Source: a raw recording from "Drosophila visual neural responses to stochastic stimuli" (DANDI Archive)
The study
The authors manipulate single cell types in the fly motion-detection circuit, mainly through ion channel expression, and ask how the timing of excitatory and inhibitory inputs sets the speed tuning of the direction-selective T4 (light edges) and T5 (dark edges) cells. Mi4 is an inhibitory input to T4.

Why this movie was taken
It is one of many recordings in living flies of different genotypes, not chosen for what it shows. This female carries tetanus toxin in Mi4 to block its synapses (T4T5_GC6f_Mi4_TNT). T4 and T5 in the optic lobe express GCaMP6f (brighter when calcium rises), imaged by two-photon microscopy at 930 nm. Left: fluorescence. Right: dF/F against each pixel's 25th percentile, -100% (black) to +2512% (white). The clip covers the first 59.69 s of a longer session: 195 frames, each averaging 4 raw frames, about 0.31 s apart (assuming 13 Hz; the series header says 3 Hz). Visual stimuli were used, but their content and timing here are not stored. Stored frames seem already motion-corrected; 263 raw frames were shifted back, so black margins, jumps and edge artefacts are possible. Stripes or uniform flicker are probably stray stimulus light. Scale not recorded; orientation may be rotated or mirrored.

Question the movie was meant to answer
How do T4 and T5 calcium signals behave during visual stimulation when Mi4 output is blocked?

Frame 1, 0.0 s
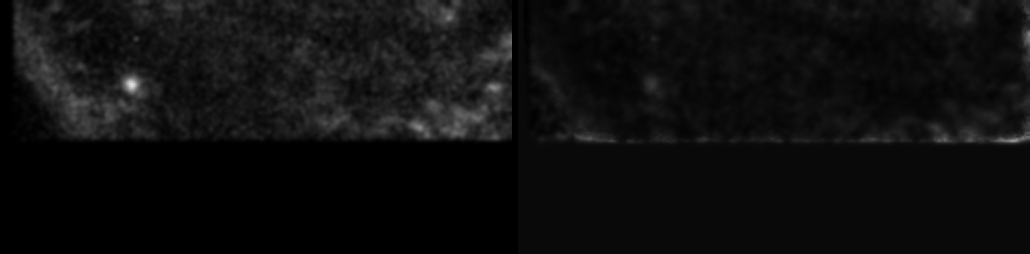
T4 and T5 neurons compute the direction of local motion in the fly's optic lobe. T4 dendrites in the medulla read moving light edges and T5 dendrites in the lobula read dark ones. Their axons end in four lobula plate layers, one for each preferred direction. In other work, T4 combines fast excitation from Mi1 and Tm3 with offset inhibition, including GABA from Mi4, which helps suppress responses to motion in the wrong direction [PMC7069908]. Here tetanus toxin should cleave synaptobrevin in Mi4 and stop its vesicle release, so the experiment asks how T4 calcium responses change without that brake. T5's only inhibitory columnar input is CT1 [PMC6338461], so T5 could serve as a comparison, but both cell types carry GCaMP6f and this frame cannot tell them apart.

Most of the labelled neuropil is near resting calcium now: fluorescence is dim and mottled, and dF/F is low across the interior. One compact spot stands out in fluorescence and, at close to +400%, in dF/F. It is probably a neurite swelling or small cell body, with either raised calcium or a baseline set low by times when it is out of view. Small patches in the neuropil on the far side from this spot look mildly active; the bright dF/F rim is probably a motion-correction edge. With stimulus timing unknown, this may be spontaneous or evoked activity.

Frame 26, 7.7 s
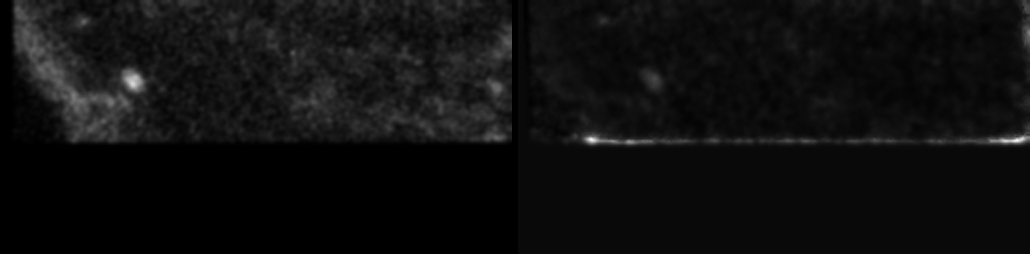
The T4/T5 population stays near resting calcium, with no broad or layer-wide rise that would mark a strong response to motion. If visual motion was shown, silencing Mi4 did not make this neuropil visibly overactive here, though without stimulus timing or a control this says little about T4 inhibition.

The mildly active patches on the far side fade by 2.5 s. GCaMP6f can decay that fast, so their neurites may have cleared calcium, but large motion-correction jumps at 0.3 and 1.2 s mean a change in focal plane is equally plausible.

The compact spot stays bright in the frames that contain it, longer than a single brief calcium transient would last, so sustained activity or high indicator content is more likely. On this wide dF/F scale its dim grey is a severalfold rise above the pixel's own baseline. Either its calcium is lower at other times, or movement carries the structure off those pixels.

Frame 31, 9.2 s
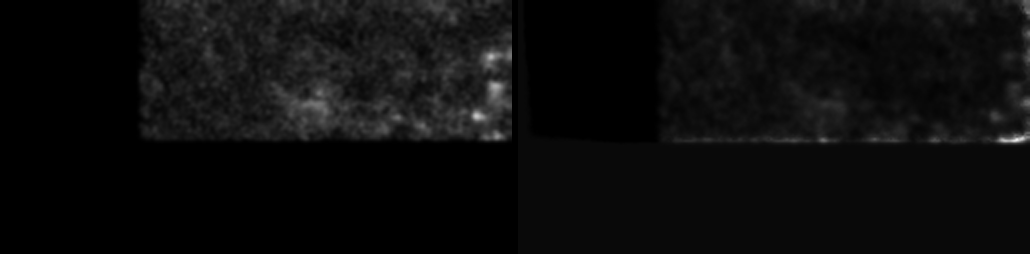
A small group of T4/T5 neurites probably raises its calcium here, while most of the neuropil stays near rest. A fibrous patch in mid-neuropil brightens from about 8.3 s, is clear by 8.6 s and holds through 9.2 s, with a faint matching dF/F rise. Puncta near the far edge flicker, then several brighten together at 9.2 s. They keep their positions across the 8.6 s correction jump, which argues against simple misalignment, but a focal shift could still contribute. Such local signals would fit a few retinotopic columns becoming active. In two control flies with intact Mi4 and one other Mi4-silenced fly, T4/T5 activity also starts to rise at about 8 to 9 s of the recording, so a shared stimulus is a plausible driver. Whether the loss of Mi4 inhibition matters cannot be told.

The band beside the compact spot contains small rings with dark centres, as expected for cell bodies whose nuclei exclude GCaMP6f. It is therefore probably T4/T5 cell-body rind, with the spot at its inner border. Their disappearance by 8.9 s is lost image coverage, not falling calcium.

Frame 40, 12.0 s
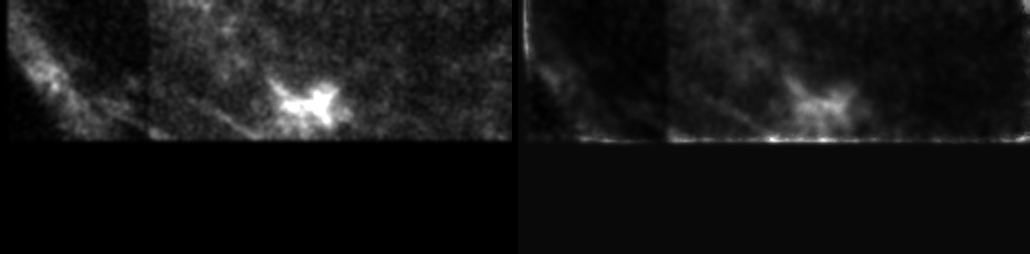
A calcium rise in the T4/T5 neurites now probably starts beside the cell-body rind and steps outward into mid-neuropil. A patch next to the rind lights up at 10.8 to 11.1 s, a fibrous streak farther out by 11.4 s, the first mid-neuropil branches at 11.7 s and, at 12.0 s, a branching patch several times brighter than before, with dF/F rising at each step. The 12.0 s patch lies where a faint one was seen until 10.2 s, so some of the same neurites may be reactivated. The neuropil between these sites brightens far less, arguing against stray light. The far-edge puncta stay bright until about 10.5 s and then fade.

A stimulus crossing successive retinotopic columns would fit. In two control flies with intact Mi4, T4/T5 activity also rises steeply at about 11.4 s of the recording, which favours shared stimulus timing over spontaneous activity. Successive correction jumps mean that focal shifts may still shape the apparent path. At 12.0 s the rind is present in only part of the averaged frames, yet it is nearly as bright as at 8.3 s with full coverage, so its signal has probably risen too. The loss of Mi4 inhibition could enlarge T4 responses, but T4 and T5 remain indistinguishable here.

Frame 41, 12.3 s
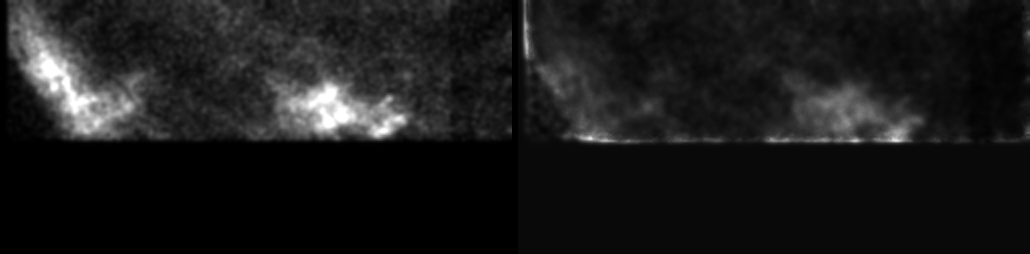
The active T4/T5 territory in mid-neuropil probably widens over this 0.3 s. Its core stays bright while a new lobe lights up on the side away from the rind, and the arm nearest the rind and the thin process beside it fade. The dF/F patch spreads the same way. That would fit neighbouring retinotopic columns joining in. However, the branching outline at 12.0 s is lost within one frame, so the case for the same neurites staying in view is weaker.

The rind and its inner border look much brighter, but this step is mostly regained coverage: only about a third of the averaged frames contained them at 12.0 s, and allowing for that they were already at least this bright. Compared with 8.3 s, when last fully covered, the rind is about twice as bright, with an elongated strand and dark-centred cell bodies clear. A calcium rise in T4/T5 cell bodies could accompany the bout, though a focal plane moving into labelled tissue would look similar. The neuropil between them stays dim, so stray light is unlikely. Neither change can be assigned to Mi4 silencing.

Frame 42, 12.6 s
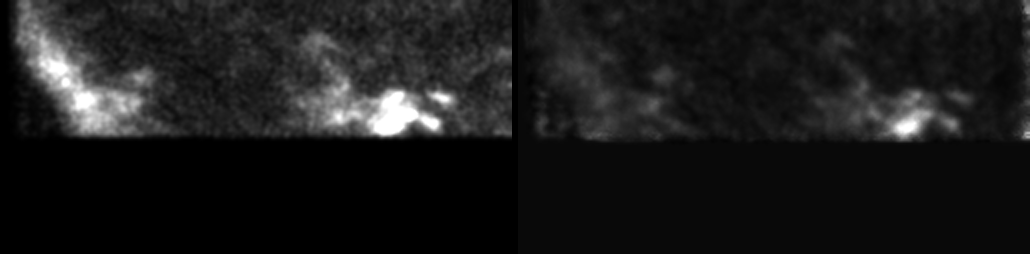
The strongest calcium activity in the T4/T5 neurites moves farther from the rind. The lobe that joined at 12.3 s becomes the brightest part of the territory, with a matching dF/F peak, and two compact spots light up beyond it where the neuropil was dim. These spots may be axon terminals or neurite swellings filling with calcium. The earlier core fades, which GCaMP6f decay could allow within 0.3 s.

This continues the spread seen in the last interval, and the brightening lobe roughly keeps its outline. The rind also stays similarly bright and shaped, so a whole-field focal change explains this step less well than the previous one, though a small shift or tilt remains possible.

A moving stimulus crossing neighbouring retinotopic columns would fit the sequence, as would successive activation of different neurites or lobula plate layers. Without stimulus timing or a control, the rise cannot be credited to lost Mi4 inhibition.

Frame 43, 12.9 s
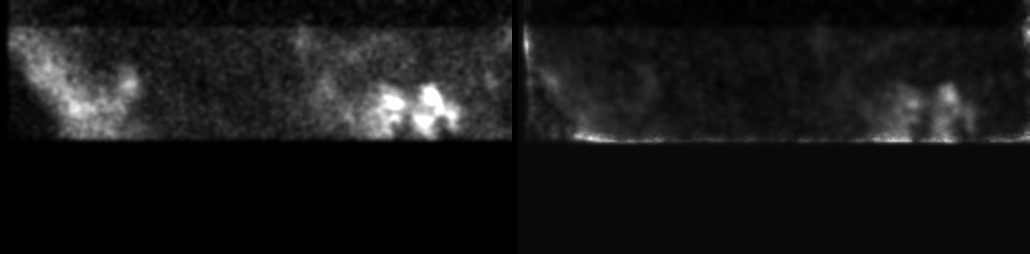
The active T4/T5 territory probably shifts another step away from the rind. The lobe that dominated at 12.6 s shrinks to a smaller patch as its dF/F peak falls, while bright, partly joined swellings fill the area around the two far-side spots, with a second dF/F peak there. Calcium may be clearing from the first neurites as it enters neighbouring ones, continuing the sequence that began at 12.0 s. The narrow dark gaps suggest separate axon terminals or branches rather than a uniformly active layer.

The evidence for a travelling response is weaker in this step. The two spots do not keep their outlines, the rind dims, and a large correction jump exposes a new margin, so movement to another focal plane could account for much of the exchange, including the loss of signal in the old lobe. Neuropil elsewhere stays dim, so activity is still confined to a small territory, with no sign of a general loss of inhibition.

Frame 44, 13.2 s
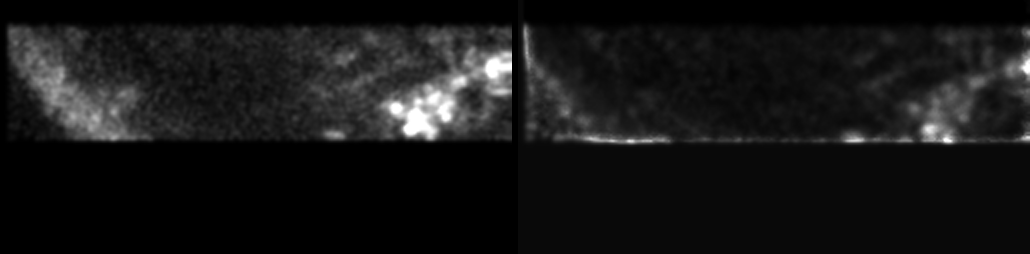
Calcium activity in the T4/T5 neurites now extends in a slanting band to the far edge of the neuropil, instead of simply passing from one site to the next. The cluster lit at 12.9 s stays bright but breaks into several rounded swellings. Smaller swellings link it to a large bright one at the far edge, where a short process joins it and the tissue was dim 0.3 s ago. Beads on thin processes would fit axon terminals with presynaptic boutons, and their alignment could reflect one lobula plate layer or a row of columns, though neither can be identified here.

The dF/F rises along the same band, but its peak at the very edge is unreliable. GCaMP6f can rise this fast, so recruitment of neighbouring neurites is possible. However, the swellings are rearranged, faint parallel fibres appear, and the rind blurs as its inner spot fades, so a focal shift probably contributes. Most neuropil remains dim, which still gives no sign of general disinhibition after Mi4 silencing.

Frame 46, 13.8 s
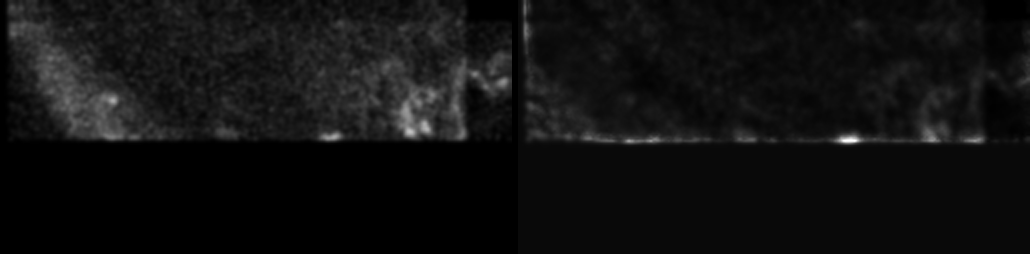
Calcium in the active T4/T5 neurites probably peaks at the far edge and then declines over this interval. By 13.5 s the cluster nearer the rind has dimmed and opened into a loop with a few bright swellings, while the far-edge swelling has enlarged and its connecting process has brightened, with dF/F rising there too. This revises my 13.2 s reading of a band rather than a handover, because activity again fades at one site as it grows at the next.

By 13.8 s the loop is dimmer but keeps roughly its 13.5 s outline, as expected if calcium is clearing from the same neurites. The far-edge collapse is less trustworthy: it falls in a strip with reduced image coverage, which lowers the averaged signal. A focal shift may also contribute, since a compact spot reappears at the rind's inner border. Most neuropil stays quiet, so activity remains local despite Mi4 silencing.

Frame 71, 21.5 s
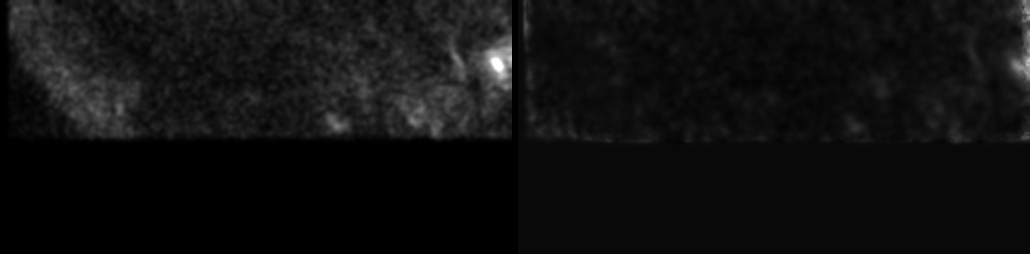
The mid-neuropil T4/T5 neurites probably keep moderately raised calcium for about four seconds after the strong bout and then return toward rest. Their cluster stays visible from 14.5 to 18.5 s, opens into a ring of swellings at 16.0 and 17.2 s, is brightest at 16.0 s, and has roughly halved by 20.0 s. GCaMP6f usually clears faster than this, so a weaker second drive is plausible.

The far edge brightens at 14.5, 16.0 and 17.5 s, and a compact swelling there stands out at 21.2 and 21.5 s. A large calcium rise in an axon terminal would fit, but the dF/F peak lies at the unreliable margin. These far-edge peaks also tend to coincide with those of a spot low in the mid-neuropil, visible from 14.5 to 18.5 s and again at 21.5 s, while the compact spot at the rind's inner border is bright only in between, from 18.8 to 20.9 s. I now favour movement between two focal planes over sustained activity in the rind spot. The same movement probably explains much of the far-edge flicker and part of the cluster's fall. Activity remains local despite Mi4 silencing.

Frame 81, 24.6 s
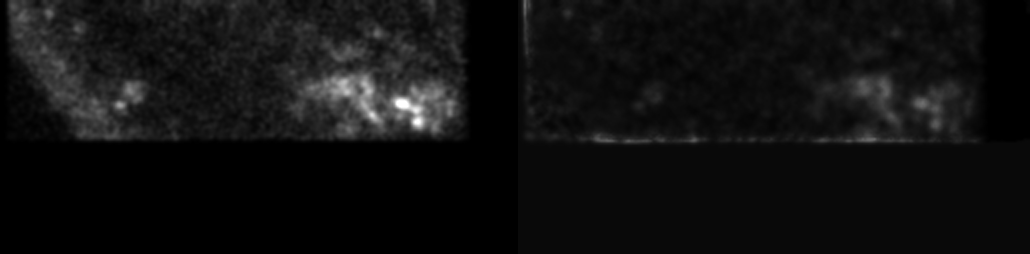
A local group of T4/T5 neurites probably becomes active again, starting near the rind and spreading outward, after about a second and a half of near-rest. A fibrous patch near the rind lights up at 23.7 to 24.0 s, in almost the same place as the streak that preceded the 12 s mid-neuropil peak. By 24.3 s it has faded as mid-neuropil brightens, and by 24.6 s a patchy territory with several bright swellings reaches toward the far edge, with a matching dF/F rise. Some of the same columns are probably recruited in the same order. A control fly with intact Mi4 also peaks at 24.6 s of its recording, which favours a shared stimulus. Correction jumps coincide with these steps, so focal shifts may contribute, although the rind stays in place and changes little by 24.6 s.

The far-edge swelling and its neighbouring process vanish together by 22.2 s as the rind's inner spot sharpens, which suggests refocusing more than calcium clearance. That spot looks like a dark-centred ring at 23.7 s, favouring a cell body over a neurite swelling. Activity remains patchy, with no general disinhibition visible after Mi4 silencing.

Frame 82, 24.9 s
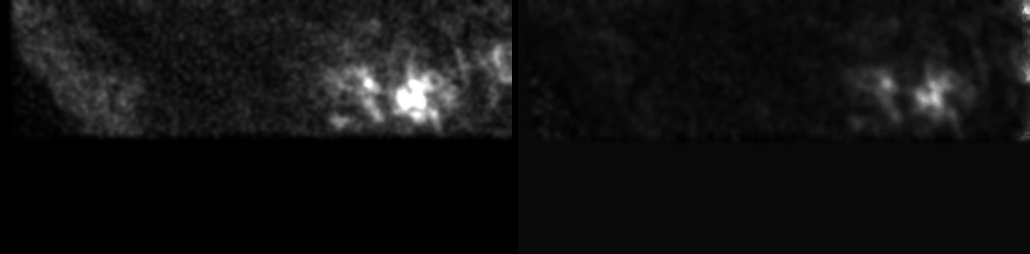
Calcium activity in the T4/T5 neurites probably concentrates in a few cells and moves another step away from the rind. The separate bright swellings on the far side merge into one intense cluster, with a matching dF/F peak well inside the tissue, where margin artefacts matter less. The part of the territory nearest the rind dims over the same 0.3 s. A smaller bright patch remains on the cluster's rindward side, separated from it by a dark gap. They could be axon terminals in neighbouring columns or in different lobula plate layers, but neither can be identified here.

Movement probably contributes. A large correction jump coincides with the step, and the spots at the rind's inner border blur away, so the focal plane may have shifted onto brighter neurites. The thin process and curved structure toward the far edge lie in or near regained coverage, so their appearance is not evidence of new activity. The neuropil between the rind and the clusters stays dim, which argues against stray light and shows no general disinhibition after Mi4 silencing.

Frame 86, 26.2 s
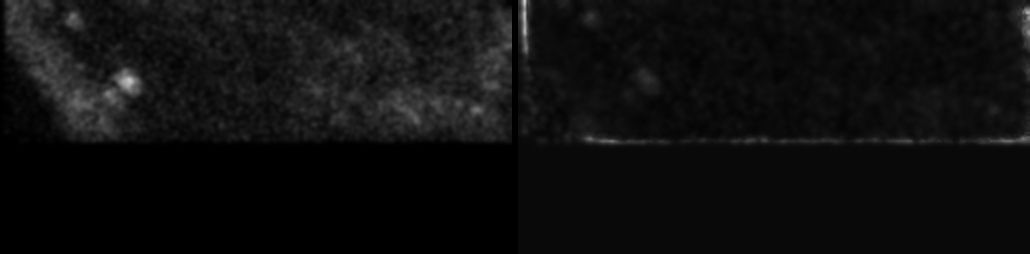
Calcium in the T4/T5 neurites probably clears from the mid-neuropil while activity passes to the far edge. The patch nearer the rind fades first, by 25.2 s. The main cluster shrinks but keeps a recognisable core until 25.8 s, as expected for decay in the same neurites. Far-edge swellings meanwhile brighten, extend inward by 25.5 s and dwindle to one spot by 25.8 s. The 24.9 s note was probably too cautious about the curved far-edge structure, which now looks like the start of this rise.

The same order appeared at 12 to 13.8 s, so a stimulus repeatedly crossing the same retinotopic columns is plausible, though unconfirmed.

The last step looks different: the far-edge spot and a steadier low patch vanish together as two compact spots appear inside the rind, so a focal shift probably hides any remaining activity. The response ends within about two seconds and stays local, so nothing here shows runaway excitation after Mi4 silencing.

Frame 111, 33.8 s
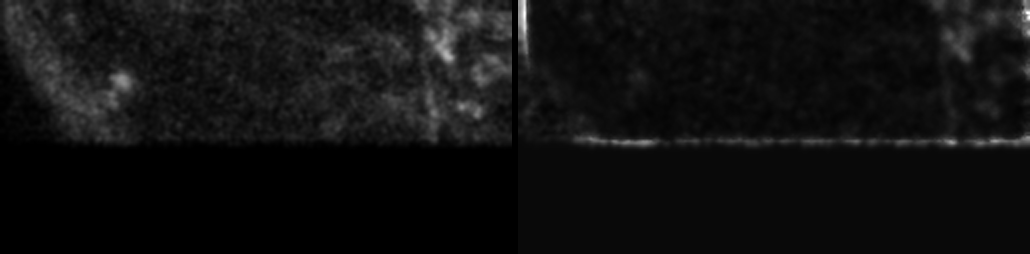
The T4/T5 neurites spend most of this interval near resting calcium, and a new group at the far side then probably becomes active between 32.6 and 33.8 s. Branching swellings, a ring-like cluster and a thin process light up together, with matching dF/F well inside the margin. Swellings and a connecting process would fit axon terminals and an axon filling with calcium. Unlike the 12 and 24 s bouts, mid-neuropil stays dim now, so different columns or layers may be recruited.

The rind keeps its position and shape, which argues against a large displacement, but its inner spot dims, so a smaller focal shift may contribute. A weaker mid-neuropil rise at 28.6 s is less convincing: the low spot reappears just as the rind spot vanishes, repeating the earlier focal-plane alternation.

Long quiet periods and confined activity still show no general disinhibition after Mi4 silencing.

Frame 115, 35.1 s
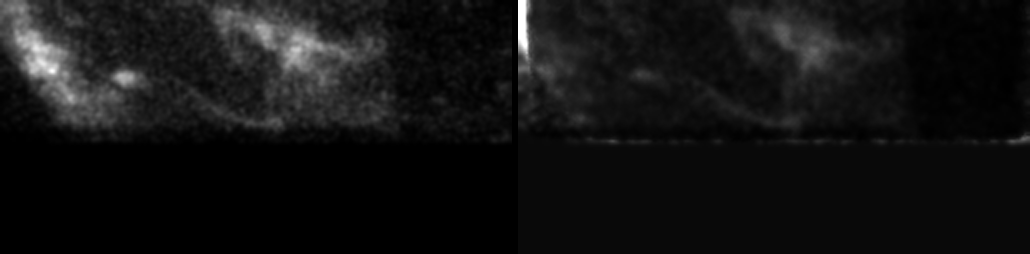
Calcium activity in the T4/T5 neurites probably passes from the far side toward the rind over about a second, opposite to the 12 and 24 s bouts. A compact swelling lights up at the inner edge of the far-side group at 34.2 s, extends as a curved chain by 34.5 s, and gives way to a bright mid-neuropil patch at 34.8 s, with dF/F following. By 35.1 s that patch is dimmer but reaches nearer the rind. Successive columns responding to motion in another direction would fit, but stimulus direction is unknown. The far-side neurites have mostly faded by 34.8 s; their later blankness is lost coverage.

The rind keeps its place, so sideways drift cannot explain the shift. A changing focal plane could contribute: the inner spot becomes two and then one, cell bodies brighten, and a thin process appears, possibly a cell-body fibre entering the neuropil. But in a control fly with intact Mi4, T4/T5 activity also peaks at 34.2 s and also reverses its course relative to its 12 s bout, so focus alone is unlikely. The reversal weakens my 26.2 s idea of a fixed repeated sequence, and because the control shares it, it cannot be credited to Mi4 silencing.

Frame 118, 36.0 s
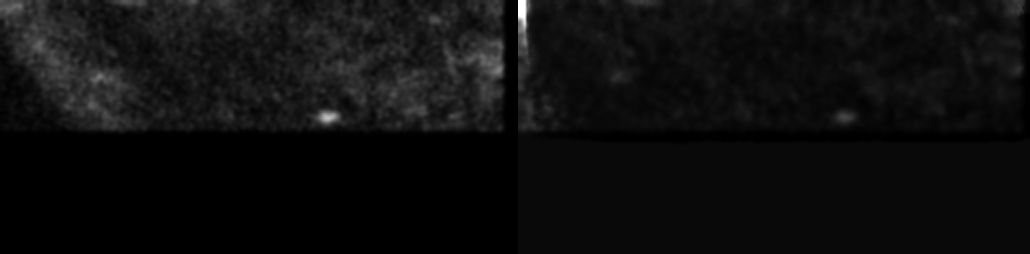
The T4/T5 neurites probably finish the bout with one more step toward the rind, then the mid-neuropil returns to near rest. At 35.4 s the strongest signal lies closer to the rind, at the edge of the imaged strip, with a matching dF/F peak, while the earlier core leaves only a dim arm. The rind's inner spot keeps its position, so sideways drift does not explain this step, and neighbouring columns becoming active in turn remains plausible. The thin process vanishes in the same step, however, so a small focal change may contribute.

The collapse by 35.7 s is too confounded to time calcium clearance. The rind dims strongly and its inner spot disappears just as the low mid-neuropil spot returns, brightening by 36.0 s. This repeats the earlier alternation, so a focal shift probably took some active neurites out of view. A weak fibrous patch at the far edge could be new activity or newly focused tissue. Nothing shows persistent or widespread excitation after Mi4 silencing.

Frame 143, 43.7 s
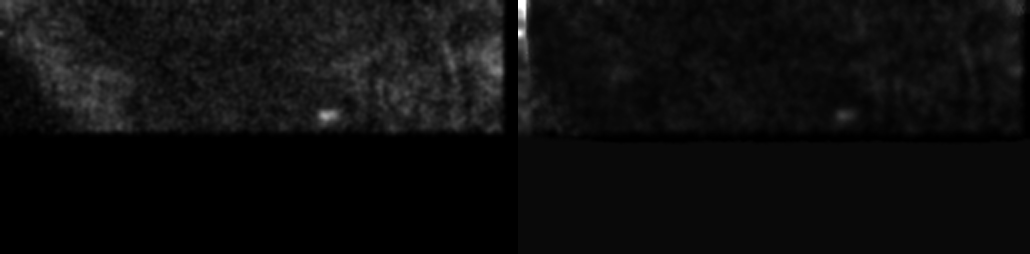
The T4/T5 neurites stay near rest through most of this interval, with no mid-neuropil bout like those at 12, 24 and 34 s. The clearest changes are two similar rises at the far edge, at 39.4 to 40.0 s and at 42.8 to 43.1 s, in a patch with an adjoining fibre. The low mid-neuropil spot is similarly bright at 36.0, 40.0, 42.8 and 43.7 s, so the focal plane is probably similar at those times, yet the far-edge patch is about 1.4 times brighter during the rises than at 36.0 or 43.7 s. That fits repeated transients in the same neurites better than refocusing alone. The patch meets the image margin, so its size and timing are uncertain.

The rind's inner spot is bright around 38.5 s and from 40.9 to 42.2 s, when the low spot is weak or missing, so tissue movement probably still alternates the two planes. At 38.5 s a short process joins it to the rind, as a cell body and its fibre might. Its dF/F rise largely reflects a baseline from out-of-focus frames, not calcium. Resting activity remains low despite Mi4 silencing.

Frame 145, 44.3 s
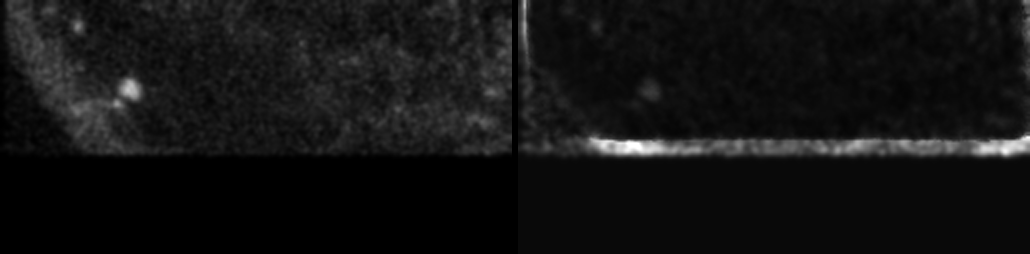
The T4/T5 neurites probably stay near resting calcium, while the tissue moves between the two focal planes inferred earlier. At 44.0 s the low mid-neuropil spot has dimmed as the rind's inner spot and the short process joining it to the rind appear faintly. By 44.3 s the rind spot is bright, with a small bead beside it, and the low spot is gone. A gradual depth change, or averaging of raw frames from both planes, would give this overlap, whereas independent calcium transients would have to trade places by coincidence.

The rind spot and a second spot along the rind shift together by a similar small amount, as moving tissue would. That displacement would leave the low spot inside the imaged area, so its loss favours a depth change. The far-edge patch and fibre fade in the same step and cannot be read as calcium clearance. The intense dF/F strip is newly covered tissue with almost no baseline, so it gives no evidence of disinhibition after Mi4 silencing.

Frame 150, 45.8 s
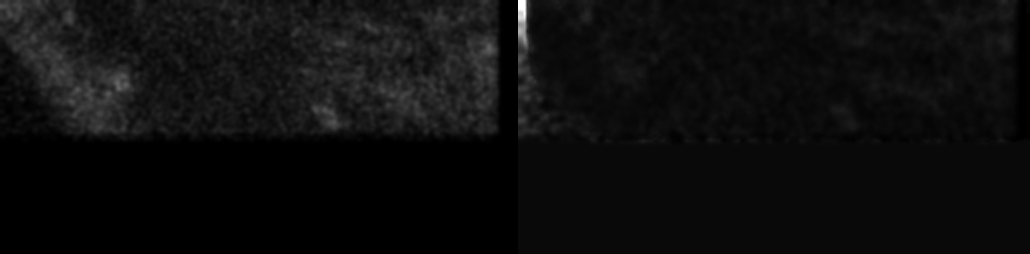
The T4/T5 neurites probably remain near resting calcium throughout, while tissue movement again switches which structures are in focus. The rind's inner spot stays visible from 44.3 to 45.5 s, briefly appearing double at 44.6 s, as expected if averaged raw frames caught it in different positions. By 45.8 s it has faded to a faint remnant just as the low mid-neuropil spot returns. That spot's location was still covered at 45.5 s, so regained coverage cannot explain its return. One more opposite exchange strengthens the case for two focal planes over independent calcium transients. Brain movement, perhaps from muscle or gut contractions, could produce it, but its source is not visible.

The weak far-edge patches flicker without building into a bout, and the bright dF/F strip vanishes with the lost coverage. Mid-neuropil has been quiet since about 36 s, so blocking Mi4 output is not producing obvious sustained T4/T5 activity in this strip. Whether a stimulus was shown remains unknown.

